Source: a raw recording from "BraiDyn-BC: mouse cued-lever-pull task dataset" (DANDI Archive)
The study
The dataset pairs wide-field calcium imaging of mouse dorsal cortex with behavioural measurements while 25 water-restricted, head-fixed mice learn over 15 sessions to pull a lever with the right forelimb within 1 s of a tone and hold it for water.

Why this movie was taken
It is one of many routine recordings, not chosen for its content. Awake male, VGluT1-Cre::Ai162, 119 days old; GCaMP6s in excitatory neurons reports population calcium, not single cells, through intact skull. Olfactory bulbs at top, visual cortex at bottom, left hemisphere on the left. Left panel: blue-excited fluorescence, fixed contrast. Right panel: blue minus violet dF/F (some blood-flow signal may remain on vessels), against each pixel's 25th percentile in the clip, -6.4% black to +28.0% white. Excerpt 0-59.4 s, 199 frames about 0.3 s apart, each averaging 9 raw frames; no spatial scale. Tones followed by successful pulls: 3.9, 16.1, 22.2, 31.8, 40.6, 46.6, 59.2 s; water about 0.2-0.3 s after each of the first six. Other pull bouts start at 9.1, 27.5, 36.7, 48.9, 54.4 s. Licks accompany most bouts.

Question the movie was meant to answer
Does activity across the dorsal cortex change around tones, pulls, licks and body movement, and if so where and when?

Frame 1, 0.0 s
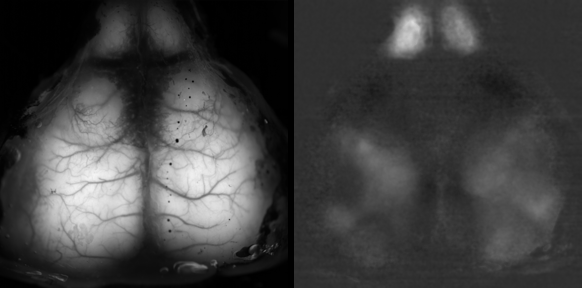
The system is the dorsal cortex of an awake mouse, both hemispheres with the olfactory bulbs in front, viewed through intact skull. Excitatory (VGluT1) neurons carry GCaMP6s, so each pixel pools calcium from many cell bodies and neuropil, and the indicator's slow decay stretches brief spiking over a second or so. In other work, frontal motor areas help drive forelimb and licking movements, somatosensory areas receive touch and limb feedback, and retrosplenial and visual areas lie medially and at the back. These areas are linked across the callosum, and arousal and movement modulate them broadly. The experiment asks which of them respond, and in what order, when a tone prompts a right-forelimb pull and water follows. Left motor and forelimb cortex would be the contralateral candidates.

The first listed tone is 3.9 s away, and the cortex is in a fairly low, patchy state. Frontal motor cortex sits at or slightly below its baseline on both sides, while roughly mirrored patches in somatosensory-parietal and posterior-lateral cortex are modestly raised. The midline stays low. The bulbs are by far the most active, the left more than the right, probably reflecting sniffing or odour input, though residual blood-flow signal could contribute. A single frame cannot show whether these patches are rising or fading.

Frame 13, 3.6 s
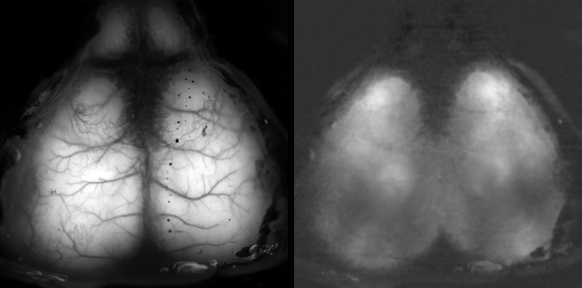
The cortex moves from a patchy state into broad bilateral activation before any listed tone or pull, so neither event in the clip can have triggered it. Frontal excitatory populations lead: both frontal-motor areas brighten by 1.2 s while somatosensory-parietal cortex on both sides sinks below baseline, deepest at 1.5 s. Activity then extends backward and toward the midline. A left lateral somatosensory focus stands out at 2.4 s, followed by medial somatosensory-parietal foci on both sides, and by 3.6 s almost all dorsal cortex is raised, with the anterior frontal areas strongest at about 20% above baseline.

The near-symmetry argues against a signal specific to the right forelimb. The body-load sensor reads only about a fifth of its session average over these 4 s, so a large postural adjustment is unlikely. An arousal rise or a movement the sensor would miss, such as whisking, is more likely, with callosal and shared subcortical input probably aligning the hemispheres. Anticipation is possible but untestable here. GCaMP6s's slow decay probably helps the signal accumulate.

The olfactory bulbs do the opposite, dropping below baseline by about 1.5 s and then partly recovering, so this is not one uniform brightness change. Their early signal was a fading transient.

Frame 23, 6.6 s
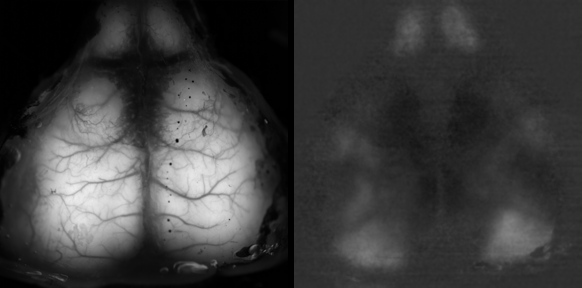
Around the rewarded trial, activity shifts from frontal motor to somatosensory cortex and then subsides. The frontal areas, already high before the 3.9 s tone, dim by 4.2 s and are near baseline by 5.1 s. Limb and trunk somatosensory cortex, by position, stays active and stands out as bilateral oblique bands from 4.5 to 5.7 s, around a weaker lateral patch that may be whisker cortex. This fits movement drive giving way to limb, mouth and postural feedback, but tone, pull, water and any licking come too close together to separate. The bands are nearly symmetric, so right-forelimb feedback alone is unlikely to explain them.

By 6.6 s the bands have largely collapsed and medial frontal and retrosplenial cortex are among the lowest areas, probably as engagement ends. Posterior, probably visual, patches persist on both sides. The bulbs rise from 4.2 s, peak near 6.0 s and then ease, perhaps through renewed sniffing. The brief branching midline signal at 4.2 s follows vessels, so it is probably residual blood flow or motion.

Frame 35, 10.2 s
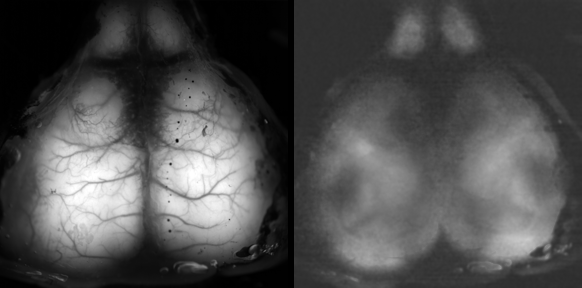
The cortex first goes quiet, then re-engages broadly with a pull bout that no listed tone or reward accompanies. At 7.2 s motor and somatosensory populations on both sides fall below baseline while the probable visual patches persist. A weak bilateral anterolateral frontal rise at 7.8 s soon fades, and somatosensory cortex is still low at 9.0 s. By 9.6 s, about half a second after the 9.1 s pull onset, nearly all dorsal cortex has risen together, with no clear frontal lead at this sampling.

By 10.2 s the somatosensory bands strengthen around a weaker lateral patch while medial frontal cortex lags. This resembles the rewarded trial, so the pattern needs neither tone nor water; limb and postural feedback, possibly licking, plus arousal are likelier drivers. It is again bilateral, probably reflecting whole-body movement or callosal and shared subcortical drive.

The bulbs dip below baseline by 7.8 s and rebound with the cortex, perhaps as sniffing resumes.

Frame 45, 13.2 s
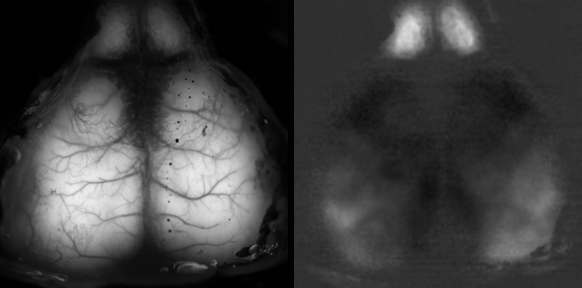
The somatosensory response to the pull bout that began at 9.1 s peaks late and then shuts off before the bout ends, and a weaker second activation follows. Limb and trunk somatosensory cortex is strongest at 10.8-11.1 s, wrapping around the weaker, possibly whisker-related patch on both sides, while anterolateral frontal cortex already falls toward baseline. Lever pulling is recorded until 12.4 s, so frontal activity at this scale wanes while the limb is still working. Sensory activity again outlasts it, consistent with continuing limb and postural feedback, here without reward.

By 11.7 s the bands have collapsed and the midline is below baseline, while the probable visual patches persist. Feedback therefore does not stay high for the whole bout; the mouse may have been holding the lever still or pulling in pieces. The fall is fast for GCaMP6s, and incomplete blood-flow correction may deepen it. Medial frontal and somatosensory cortex rise again at 12.3-12.6 s, as the pull bout ends and with no licks recorded, so lever release or a posture change could drive it. At 13.2 s only posterior-lateral patches remain clearly raised.

The bulbs dip at 11.7 s, surge to their highest at 12.6 s and stay high as cortex falls, so their drive is partly separate, possibly sniffing.

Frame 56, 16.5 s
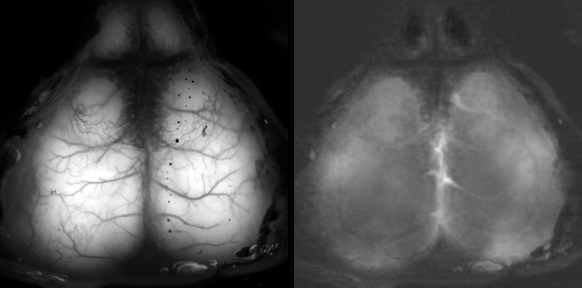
Excitatory activity swings between widespread silence and bilateral activation, then the second tone and rewarded pull arrive on a cortex that is already rising. Frontal-motor and medial cortex fall well below baseline at 13.8 s, then by 14.1 s rebound abruptly with lateral, possibly whisker, somatosensory cortex, to 11-15% on both sides, without a listed tone or pull. They fall again by 15.0 s. Such speed is unlikely to be GCaMP6s decay alone, so residual blood-flow signal may contribute. The probable visual patches, persistent earlier, become the deepest low at 15.3 s, so their activity is not tonic.

Frontal-motor cortex is rising again by 15.6 s, before the 16.1 s tone, and by 15.9 s lateral somatosensory cortex has joined while medial parietal cortex lags. This favours arousal, whisking or perhaps anticipation over a tone response; the body-load sensor is low over these two seconds. At 16.5 s, after tone and water, nearly all dorsal cortex is raised. The midline sinus and its tributaries again light up, as at 4.2 s, too soon for ordinary hyperaemia. The brain image does not shift sideways with it, so a brief change in sinus blood or an axial movement during the pull or lick is likelier.

The bulbs sink below baseline by 15.0 s and only partly recover.

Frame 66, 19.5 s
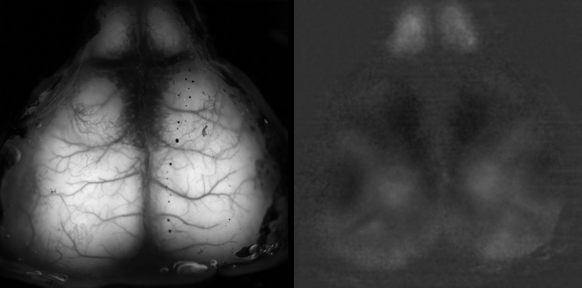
The second rewarded pull again hands activity from frontal-motor to somatosensory cortex, now with movement within the somatosensory band while the lever is still being pulled (to 19.0 s). At 17.1 s, about a second after the tone, frontal areas are still raised, but the strongest response is an anterolateral focus in right somatosensory cortex, probably forelimb territory. By 17.4-18.0 s the peak shifts to a posteromedial focus, probably hindlimb or trunk cortex, which also brightens on the left. Limb and postural feedback, perhaps as the mouse holds or braces, would fit this order, and the body-load sensor reads twice its average over 16-18 s.

The right side is stronger, about 20% against 15% in the forelimb focus, although the pulling forelimb projects mainly to the left, so feedback from that limb alone is unlikely; left-limb bracing is possible. The lateral, possibly whisker, patches and then frontal-motor cortex fall to or below baseline by 18.6-18.9 s, while the posteromedial foci fade last as the bout ends and are still faint at 19.5 s.

The midline vessel signal is gone by 17.1 s, so it was a brief event rather than lasting hyperaemia. The bulbs rebound to a peak near 18.3 s and then ease, lagging the pull as after the first reward, perhaps through renewed sniffing.

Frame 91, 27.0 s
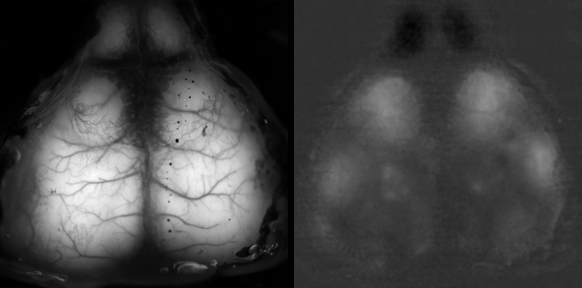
Excitatory activity cycles between two patterns: frontal-motor plus lateral somatosensory before pulling, then limb and trunk somatosensory afterwards. At 20.1 s nearly all dorsal cortex falls silent, 3-6% below baseline. Frontal-motor cortex then switches on abruptly on both sides at 20.4 s and holds about 17% at 21.0-21.6 s, while the body-load sensor stays low. Lateral, possibly whisker or mouth, cortex is raised too, with a right focus at 21.3 s, whereas the posteromedial somatosensory foci and probable visual areas sit below baseline. The frontal burst is already waning at 21.9 s, before the 22.2 s tone, so that tone did not start it. Frontal cortex rises again at 22.5 s with nearly all dorsal cortex, as pull and water come and the midline vessels flash as at 16.5 s.

The somatosensory bands flare from 22.8 s, more on the right again, and peak near 23.7 s as frontal activity wanes. The posteromedial foci outlast the rest at 24.6 s, consistent with lingering postural feedback.

After a lull, the frontal-lateral pattern returns by 27.0 s, before the untoned 27.5 s pull. This favours movement preparation, whisking or arousal over a tone response, although the similar burst at 14.1 s was not followed at once by a pull.

The bulbs run nearly opposite to frontal cortex: low at 21.9 s, raised at 23.4 s, low again by 25.8 s.

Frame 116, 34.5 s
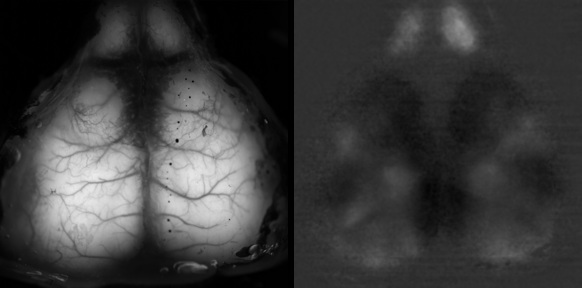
The cortex repeats its post-pull somatosensory response twice and, between them, fires a brief frontal and whisker-area burst while the body is nearly still. At 28.2 s, as the untoned pull bout ends, activity has spread from frontal-motor and lateral cortex to nearly all dorsal cortex, strongest in the limb and trunk bands. Frontal cortex is well below baseline by 29.4 s.

Frontal-motor cortex begins to rise at 30.6 s, and at 30.9 s both frontal areas reach about 16% and both lateral, probably whisker, patches 18% on the left and 26% on the right, while visual cortex drops to its floor. The body-load sensor is low, so a bout of whisking with arousal is the best guess; in other work whisker motor and sensory cortex help start whisking [PMC5196025]. The burst fades within about a second, and frontal cortex is only about 2% above baseline at the 31.8 s tone, so activity does not build steadily into every pull.

At 32.1 s, just after water, activity is broad and the midline vessels light up as at 16.5 and 22.5 s. The posteromedial foci dominate both sides at 33.3-33.6 s, probably hindlimb or trunk feedback, while pulling continues and body movement is strong. They are faint by 34.5 s as frontal and retrosplenial cortex fall.

The bulbs rise with cortex at 32.1 s and stay high afterwards, so their opposition to frontal cortex is not strict.

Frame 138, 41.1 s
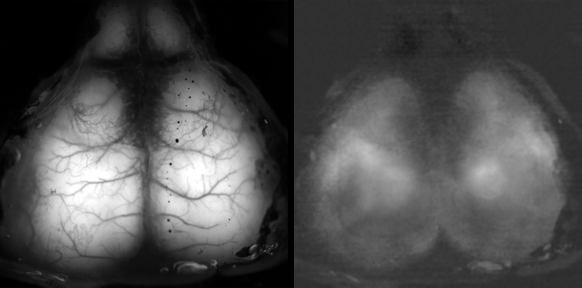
The cortex shows frontal activity before two pulls, and the size of the somatosensory response follows the size of the pull. Medial parietal-retrosplenial cortex and a right posterior-lateral, possibly whisker, focus rise first at 35.1-35.4 s. Frontal-motor cortex joins at 35.7-36.0 s with modest lateral activity, while limb somatosensory and visual areas stay low. The rise lapses at 36.3 s and returns with the untoned 36.7 s pull, as visual cortex is deeply suppressed. That pull lasts only about 0.3 s, with no licks. Limb and lateral somatosensory cortex responds briefly on both sides at 36.9-37.2 s, to about 8-10%, and by 37.8 s dorsal cortex is below baseline. The handover is therefore present but small and short.

The frontal-lateral pattern rebuilds from 38.7 s, peaks at 39.3 s and then holds at a lower level as probable forelimb somatosensory cortex rises to about 10% by 39.9 s, before the 40.6 s tone and with little body movement. This favours preparation, whisking or arousal. By 41.1 s, just after water, the limb and trunk bands flare: a compact posteromedial focus on the right, a longer band on the left. Raw fluorescence brightens there too, supporting real calcium. Frontal cortex remains active, so feedback joins before motor drive wanes. The bulbs peak near 37.5 s, as cortex falls quiet, and are low at 41.1 s.

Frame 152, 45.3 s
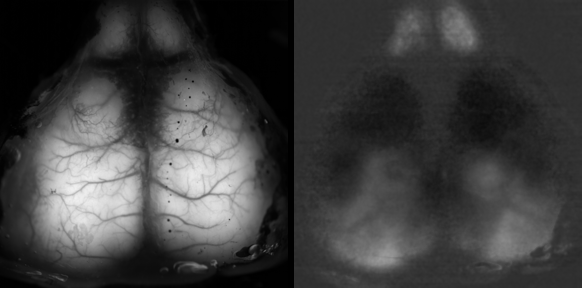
The response to the fifth rewarded pull of the clip moves through the body map of somatosensory cortex, then collapses. The limb bands strengthen on both sides by 41.7 s as frontal-motor activity wanes. By 42.3-42.6 s the peak is an anterolateral focus in left somatosensory cortex, probably forelimb territory, on the side expected for the pulling limb and while the lever is still held. The lever bout ends at 43.0 s. At 43.8-44.1 s, about 3 s after the tone, the peak has switched to the right posteromedial focus, probably hindlimb or trunk, which reaches the display limit of 28%. The body-load sensor reads its highest of the clip over 42-44 s, so lever release followed by bracing or a posture change fits well. Activity this late suggests renewed feedback, not just GCaMP6s decay.

By 44.7 s frontal-motor cortex and the left lateral, possibly whisker, patch are below baseline. At 45.3 s the bands are faint while probable visual cortex, strong at 43-44 s, outlasts them. Midline vessels show weakly at 41.7 and 43.2-43.8 s; the later signal could include hyperaemia.

The bulbs rise from 41.4 s, stay high to 43.8 s, dip at 44.7 s and rebound, probably with sniffing.

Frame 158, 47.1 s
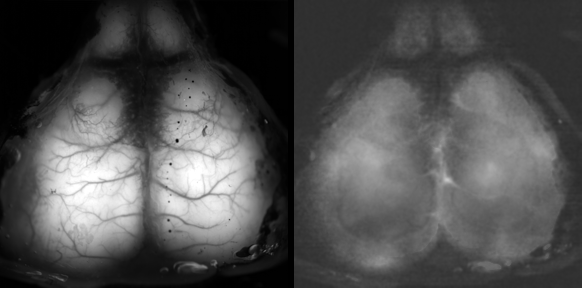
Frontal-motor cortex swings from its deepest silence in recent seconds to strong bilateral activity within about a second, then the sensory response joins. Frontal and lateral somatosensory areas bottom out at 45.6 s. Medial frontal cortex recovers first by 45.9 s, and both frontal areas are above baseline at 46.2 s, clearly before the 46.6 s tone, again favouring preparation, arousal or movement. Frontal cortex and the lateral, possibly whisker or mouth, areas peak at 46.5 s; frame averaging may let that peak include the tone.

By 46.8 s, around pull and water, activity spreads broadly while the frontal peak eases. At 47.1 s an anterolateral left somatosensory focus, probably forelimb, and the right posteromedial focus, probably hindlimb or trunk, emerge, as after the previous reward but now together and sooner. The left posteromedial counterpart had stayed low through 46.5 s, so the sides can differ locally. Midline vessels light up again, probably from movement.

The bulbs fade as frontal cortex rises, the left below baseline, then partly recover.

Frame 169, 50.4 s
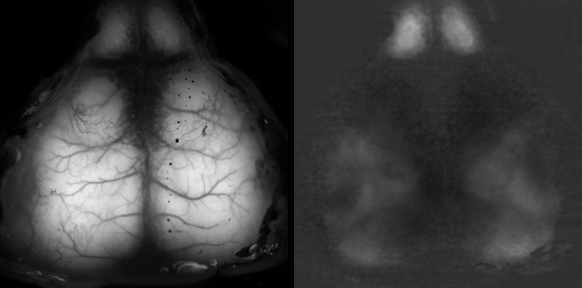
Limb and trunk somatosensory cortex takes over from frontal cortex after the reward, then a new, untoned pull at 48.9 s arrives while it is still active. By 48.3 s frontal-motor cortex is only slightly above baseline and posteromedial somatosensory cortex, probably hindlimb or trunk, is strong on both sides around low, possibly whisker, patches. At 48.9-49.2 s the bands surge as the pull begins. The right posteromedial focus reaches the display limit again, as at 43.8-44.1 s, but now the activation extends forward into probable forelimb cortex, which reaches about 26% on both sides. New limb and postural feedback probably adds to ongoing drive and lingering GCaMP6s calcium; the body-load sensor reads three times its average over 48-50 s.

Frontal cortex recovers only modestly by 48.6 s, so a strong frontal build-up does not precede every pull. Midline vessels fade by 48.3 s and show only a trace at 48.9 s. Licks are recorded at 49.0-49.2 s, so neither pulling nor licking is enough by itself to produce the strong flash seen on toned trials.

By 50.4 s the bands are faint and medial cortex is below baseline although the lever bout runs to 50.7 s, so feedback again falls before pulling ends. The drop is fast for GCaMP6s decay alone; imperfect blood-flow correction may contribute. The bulbs strengthen from 48.6 s and stay high, probably with sniffing.

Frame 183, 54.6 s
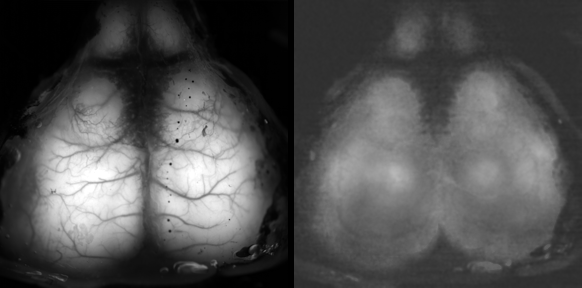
The cortex passes from a brief sensory rebound through deep silence into one of its clearest frontal build-ups before an untoned pull. Limb and trunk somatosensory bands return on both sides at 50.7-51.0 s, as the lever bout that started at 48.9 s ends, so release or a posture change is likely. By 51.9-52.2 s frontal and somatosensory populations are far below baseline and the body-load sensor is low, while probable visual cortex, raised since 50.7 s, outlasts them; perhaps a quiet, disengaged state.

Frontal and medial cortex then recover first at 52.5 s. Visual cortex fades then but briefly rises again with them at 52.8 s, more on the right. Frontal-motor cortex stays strong through 53.1-54.0 s, well before the 54.4 s pull. With no listed tone, this again favours preparation, arousal or uninstructed movement. The posteromedial foci, right before left, and the lateral patches also appear before the pull, so these foci are not purely pull feedback. Body movement is only a fifth of average over 52-54 s, which argues against strong bracing; whisking, a small limb movement or shared cortical drive remain possible. At 54.6 s activity is broad, with the left focus now strongest and raw fluorescence brighter there, while the frontal peak eases.

The bulbs collapse after 51.3 s, then partly recover, mainly on the left.

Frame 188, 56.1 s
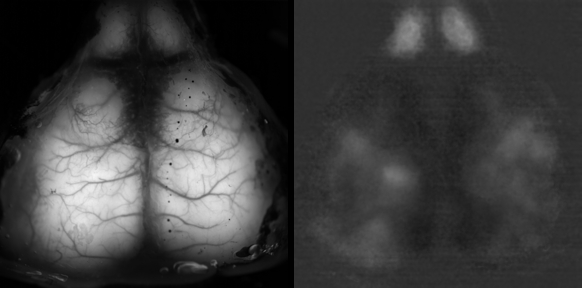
Limb and trunk somatosensory cortex takes over from frontal cortex after the untoned 54.4 s pull, so the handover again needs neither tone nor water. As frontal-motor activity wanes from 54.6 s, the left posteromedial focus, probably hindlimb or trunk, brightens first. Far-lateral patches on both sides, possibly mouth or secondary somatosensory cortex, are strong at 54.9-55.2 s and then ease. The limb bands peak around 55.5 s, when the right side is strongest at its anterolateral end, probably forelimb cortex.

This left-hindlimb, right-forelimb arrangement reverses the diagonal seen at 47.1 s, so the favoured side is not fixed by the pulling limb. Variable bracing, perhaps by diagonal limb pairs, is a guess that would fit.

By 56.1 s frontal and medial cortex are slightly below baseline and the left posteromedial focus fades last, beside a faint left visual patch. The bulbs surge on both sides from 55.2 s and stay high as cortex quiets, probably with renewed sniffing.

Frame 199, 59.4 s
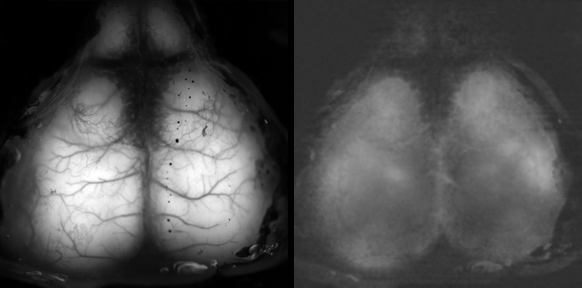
Frontal-motor cortex again builds before the cue, and widespread activation follows the 59.2 s tone, so the clip ends as another trial begins. Frontal and lateral somatosensory populations are far below baseline at 56.7 s, with faint left posteromedial and visual patches lingering. Anterolateral frontal cortex recovers first on both sides by 57.6 s, while parietal and posterior cortex are still suppressed. Frontal and lateral, possibly mouth or whisker, areas are strong by 58.8 s, 0.4 s before the tone and with little body movement, favouring preparation, arousal or whisking.

By 59.4 s, as the lever pull starts, activity reaches nearly all dorsal cortex. The frontal peak, already easing by 59.1 s, is joined by right lateral somatosensory cortex and the left posteromedial focus; tone, early pull and ongoing movement cannot be separated. Midline vessels light up although no water or lick contact is recorded here, so consumption is not required; the start of a toned pull is enough.

The bulbs fade from 57.3 s, fall below baseline by 58.2 s as frontal cortex rises, then partly recover, especially the left.

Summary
Excitatory neurons across dorsal cortex alternated between two largely bilateral patterns, separated by quiet spells. Frontal-motor and lateral, probably whisker, areas were active in bursts, often in the seconds before a pull (3.6, 14.1, 20.4-21.6, 30.9, 39.3, 46.5, 53.7 and 58.8 s). Activity then spread across nearly all dorsal cortex at pull onset, and limb and trunk somatosensory bands took over as frontal cortex waned (4.5-5.7, 10.8-11.1, 17.1-18.0, 23.4-23.7, 33.3, 41.7-44.1, 49.2 and 55.5 s). Posteromedial foci, probably hindlimb or trunk cortex, often faded last. The bands followed body movement closely (correlation with the load sensor in 2 s bins about 0.85) and frontal cortex did not (about 0.05). Preparation, arousal or whisking followed by limb and postural feedback would explain this order, with callosal and shared subcortical input probably aligning the hemispheres.

Between bouts, dorsal cortex fell below baseline. Probable visual patches sometimes outlasted the rest (7.5, 51.9 s) and sometimes fell as far (20.1, 57.9 s). The cycle varied: the 30.9 s burst had faded by the tone, and the very short 36.7 s pull drew only a brief, small response. The olfactory bulbs followed a partly separate rhythm, probably linked to sniffing.

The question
Yes, in part. Frontal cortex averaged about 10% above baseline just before the seven tones against 4% over the clip, more than nearly all random alignments, but it was waning at 22.2 and 31.8 s, and untoned pulls at 9.1 and 36.7 s had no such lead. From pull onset nearly all cortex rises, and somatosensory bands dominate from about 0.5 to 3 s. The frames at 46.2-47.1 s show build-up and spread, 48.3-49.2 s a second surge, and 54.6-56.1 s the handover without tone or water. The bands often collapse before the lever bout ends.

Movement explains the bands better than tone or reward: they follow untoned pulls too, and in a day-4 clip of this mouse with 13 missed tones and no pulls or licks, limb cortex varied about half as much while frontal cortex varied equally. Frontal bursts occur with the load sensor low, so preparation, arousal or whisking are candidates. Tone, pull, water and licks lie too close together to separate at 0.3 s. The midline sinus flashes after toned pulls and at most faintly at untoned ones; no sideways image shift accompanies it, and its cause is open. One clip cannot show learning.

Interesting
1. At 30.9 s both whisker patches (18 and 26%) and both frontal areas (16%) fired for under a second with no pull, lick or large body movement. Whisking is my best guess, since whisker motor and sensory cortex help start it [PMC5196025]. Large brief aberrant events occur in some GCaMP6 lines [PMC5604087], so that alternative needs excluding. The burst is certain, its cause is not. Whisker video and a local field recording would test it.

2. The bulbs and probable visual cortex are lowest about 0.6-0.9 s before frontal peaks and higher 2 s after. Sniffing may pause, and visual drive fall, as the mouse prepares. Confidence is moderate in this clip and low in general: the relation was weaker on day 4 and absent in a day-12 clip of this mouse. Nasal airflow, pupil tracking and a calcium-insensitive GFP control would test it.

3. The strongest somatosensory focus changes side and body region: right forelimb at 17.1 s, left forelimb at 42.6 s, then right hindlimb or trunk at 44.1 s, when body movement was greatest. The hemispheres still move almost together, so these are modest biases. Lever release and bracing could cause them. Paw tracking or force sensors, with somatotopic mapping, would test it.

